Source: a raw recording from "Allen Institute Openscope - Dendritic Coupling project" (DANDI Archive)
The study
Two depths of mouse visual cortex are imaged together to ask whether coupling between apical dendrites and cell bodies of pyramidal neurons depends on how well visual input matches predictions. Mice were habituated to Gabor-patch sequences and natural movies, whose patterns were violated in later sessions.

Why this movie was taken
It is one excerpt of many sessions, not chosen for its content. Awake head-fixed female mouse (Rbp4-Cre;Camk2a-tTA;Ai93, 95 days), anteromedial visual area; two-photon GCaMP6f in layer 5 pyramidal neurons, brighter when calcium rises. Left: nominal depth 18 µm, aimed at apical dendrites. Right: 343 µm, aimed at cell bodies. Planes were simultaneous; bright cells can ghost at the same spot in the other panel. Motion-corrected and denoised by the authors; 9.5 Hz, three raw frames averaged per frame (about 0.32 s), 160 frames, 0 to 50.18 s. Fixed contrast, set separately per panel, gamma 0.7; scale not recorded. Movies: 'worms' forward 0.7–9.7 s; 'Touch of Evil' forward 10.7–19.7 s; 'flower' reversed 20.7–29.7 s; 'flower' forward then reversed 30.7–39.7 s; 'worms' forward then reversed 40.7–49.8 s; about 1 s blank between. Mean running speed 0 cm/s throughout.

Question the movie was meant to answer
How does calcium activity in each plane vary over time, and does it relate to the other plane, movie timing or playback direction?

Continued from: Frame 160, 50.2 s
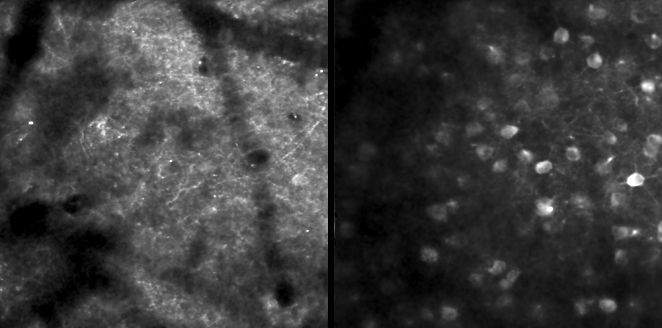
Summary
Layer 5 pyramidal neurons combine input near the soma with input to an apical tuft beneath the pia. Back-propagating spikes and dendritic calcium spikes can link the two, and both brighten GCaMP6f. Until about 31 s, activity was sparse: single somata gave brief, probably burst-driven transients (1.9, 8.8, 15.5, 19.6, 20.2, 21.8 s), and tuft branches lit clearly only around 9.5 s, faintly or at the margin near 15.5 and 20 s. From 31.6 s, stretches of tuft lit together and mostly cleared within about a second. Some sets appeared once (31.9, 36.0–36.3 s); others returned: a fork, arc and curved branch lit at 34.7, 40.4–40.7 and 47.3–48.0 s. At 44.5–44.8 s the oval soma saturated as widespread branches lit; another fork followed at 45.4–45.8 s. The most widespread event, at 47.0–47.7 s, combined several of these dendritic sources as somata far apart brightened. Both planes quieted by 48.9 s, then somata and a few branches reactivated by 50.2 s. Soma-sized superficial patches were mostly ghosts of bright deep cells.

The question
Partly. Both planes vary from sparse (24.9 s) to dense (47.3 s), and they do relate. Specific branches lit with specific somata more than once: a straight branch with the radiating soma (15.5, 33.1, 50.2 s), the arc with the large lower soma (40.7, 47.7 s), a fork with the lower-edge soma (45.8, 47.7 s) and one branch set with the oval soma (faintly at 34.1 s, strongly at 44.8 s). Single close matches joined the angular soma at 36.3 s and the upper soma at 48.3 s. Other somatic events, such as the oval cell's smaller one at 8.8 s and a small lower soma's at 40.1 s, had no visible branches. These are timing matches, not traced cells, and 0.32 s sampling cannot say which compartment led.

The movie does not resolve timing or direction. No collective response followed every onset, ending or reversal. Activity at 40.4 and 50.2 s followed endings, but earlier endings brought little or none in the tuft. The presumed 'flower' reversal brought a lull, whereas 'worms' activity began before its reversal. Time and movie identity are confounded.

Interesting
1. *Coupling may be graded by burst size.* The oval soma saturated at 34.1 and 44.8 s, but its unsaturated ghost was about twice as bright the second time and the branches over four times as bright. Weak bursts may fade before reaching the tuft while strong ones trigger dendritic calcium spikes. In V1, about 40% of somatic transients attenuate in this way, depending on amplitude, and very few tuft events lack a somatic partner [PMC6974354]. Confidence is moderate, from two bursts in one likely parent; tracing and faster imaging along the trunk would test it.

2. *Several tufts overlap and fire together.* At 47.7 s the brightest branches resembled the 40.7 and 45.8 s patterns superimposed, as the two somata paired with those patterns both saturated. Recurrence is fairly sure; that two parents share an input is a guess. Longer recordings, branch correlations and reconstruction would test it.

3. *Tuft activity came in clusters without running.* It was densest late here, but in a V1 recording from the same mouse on the same day the large tuft events came early and the end was nearly quiet, so a steady build-up is not a general feature. Arousal, stimulus content or chance could set the clusters. Pupil tracking, randomised movie order and many repeats, with neuromodulator manipulation, would test this.

